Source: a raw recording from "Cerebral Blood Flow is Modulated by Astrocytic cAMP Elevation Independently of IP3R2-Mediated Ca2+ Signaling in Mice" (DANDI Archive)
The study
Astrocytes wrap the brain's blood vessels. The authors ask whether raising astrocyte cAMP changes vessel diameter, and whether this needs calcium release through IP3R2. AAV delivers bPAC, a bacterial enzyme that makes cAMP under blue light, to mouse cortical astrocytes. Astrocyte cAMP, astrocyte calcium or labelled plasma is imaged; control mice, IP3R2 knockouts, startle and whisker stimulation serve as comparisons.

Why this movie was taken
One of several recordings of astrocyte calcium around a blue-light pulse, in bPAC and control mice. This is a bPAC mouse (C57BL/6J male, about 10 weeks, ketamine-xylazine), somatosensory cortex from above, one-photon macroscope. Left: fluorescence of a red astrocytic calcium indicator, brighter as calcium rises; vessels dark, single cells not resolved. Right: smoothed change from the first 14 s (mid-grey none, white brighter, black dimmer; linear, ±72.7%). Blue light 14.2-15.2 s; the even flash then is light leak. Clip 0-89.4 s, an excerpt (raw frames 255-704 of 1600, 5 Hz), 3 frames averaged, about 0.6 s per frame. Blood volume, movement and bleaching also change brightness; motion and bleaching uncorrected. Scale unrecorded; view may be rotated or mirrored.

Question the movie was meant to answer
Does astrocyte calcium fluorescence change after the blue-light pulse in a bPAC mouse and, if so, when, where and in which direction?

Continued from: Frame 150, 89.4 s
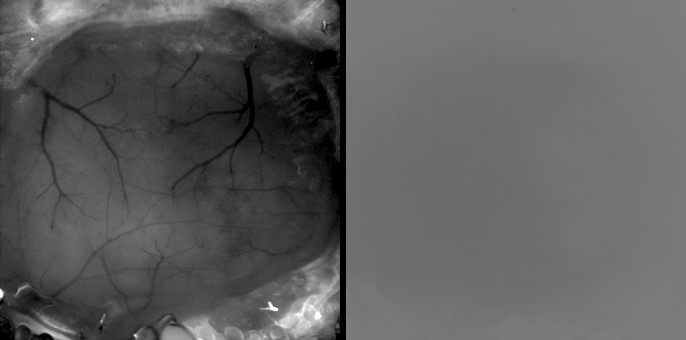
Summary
Astrocytes keep cytosolic calcium low by pumping it into the endoplasmic reticulum and out of the cell. Opening store or membrane channels raises it. Here bPAC should make cAMP inside astrocytes during a one-second blue pulse. The cells' pooled calcium signal stayed flat within 1% until the pulse, when leaked light lifted cortex and bone evenly by about 10–13% (14.4 s). It then rose across the exposed cortex as the pulse ended, growing after the light was off to about 50–60% above baseline centrally by 16.2 s. The middle peaked near 17.4–18.0 s at about 66%, with tissue in and beside the close-up above the map's 72.7% ceiling; the outer cortex peaked lower, at 33–37%, and up to a second later. The signal then fell to 23–27% by 24 s and 14–17% by 28 s, probably as pumps outpaced release. A near-plateau at 10–13% around 35–38 s gave way to a second, quickening decline that crossed baseline first at the upper margin (about 53 s) and then in the middle (about 64 s). The signal ended about 12% below baseline in the close-up and 10% in the middle. No second transient or clear change in surface-vessel width appeared.

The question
Yes: astrocyte calcium fluorescence rose after the pulse. The rise covered nearly the whole exposed cortex, was weaker and slightly later at its margins, and peaked about three seconds after light onset. The frames at 15.6–16.8 s show it best, because the signal grew in the dark while the lower bone changed little; those from 20.4 to 28.2 s show recovery. The movie answers clearly on occurrence, timing, place and direction, but only partly on size, because the map clips near the close-up, and on the late dip, which bleaching or blood could explain. One control mouse given the same pulse showed the flash, no rise and a slow drift to about 6% below baseline. Two other bPAC mice rose by about 30% and 65%, and two further recordings listed under this mouse's identifier by about 20% (1 s) and 43% (200 ms). That supports a bPAC-dependent rise of variable size and argues against light-evoked arousal or indicator photoactivation as the main cause, but one control is thin evidence, cAMP was not imaged, and IP3R2's role needs the knockouts.

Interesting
First, calcium rose across the cortex with no sharp front, yet the margin reached half its rise about 0.4 s after the middle. Many cells were probably driven in parallel, with those receiving less light or carrying less bPAC responding later; fast spread between cells is not excluded. I am confident of the pattern at this resolution, not the mechanism. Faster cellular imaging, a cAMP sensor and graded or patterned light would test it.

Second, recovery had distinct phases: halving roughly every 3.5–4 seconds, then a near-plateau, then a decline that sped up from about 40 to 60 s. The plateau could reflect lingering cAMP or store refilling; indicator photoactivation is unlikely because the control kept no residue. The renewed decline is not simple pumping, which should slow down. I am fairly sure of the phases. Phosphodiesterase or SERCA inhibitors and simultaneous haemoglobin imaging would separate these.

Third, the signal overshot baseline, starting at the upper margin, spreading into the close-up, and levelling off at the margin. Drift like the control's could explain about half of the deepest loss; the rest could be a calcium undershoot or more blood in the tissue. My confidence in the cause is low. No-pulse recordings, a calcium-insensitive fluorophore and haemoglobin imaging would distinguish undershoot, bleaching and blood.

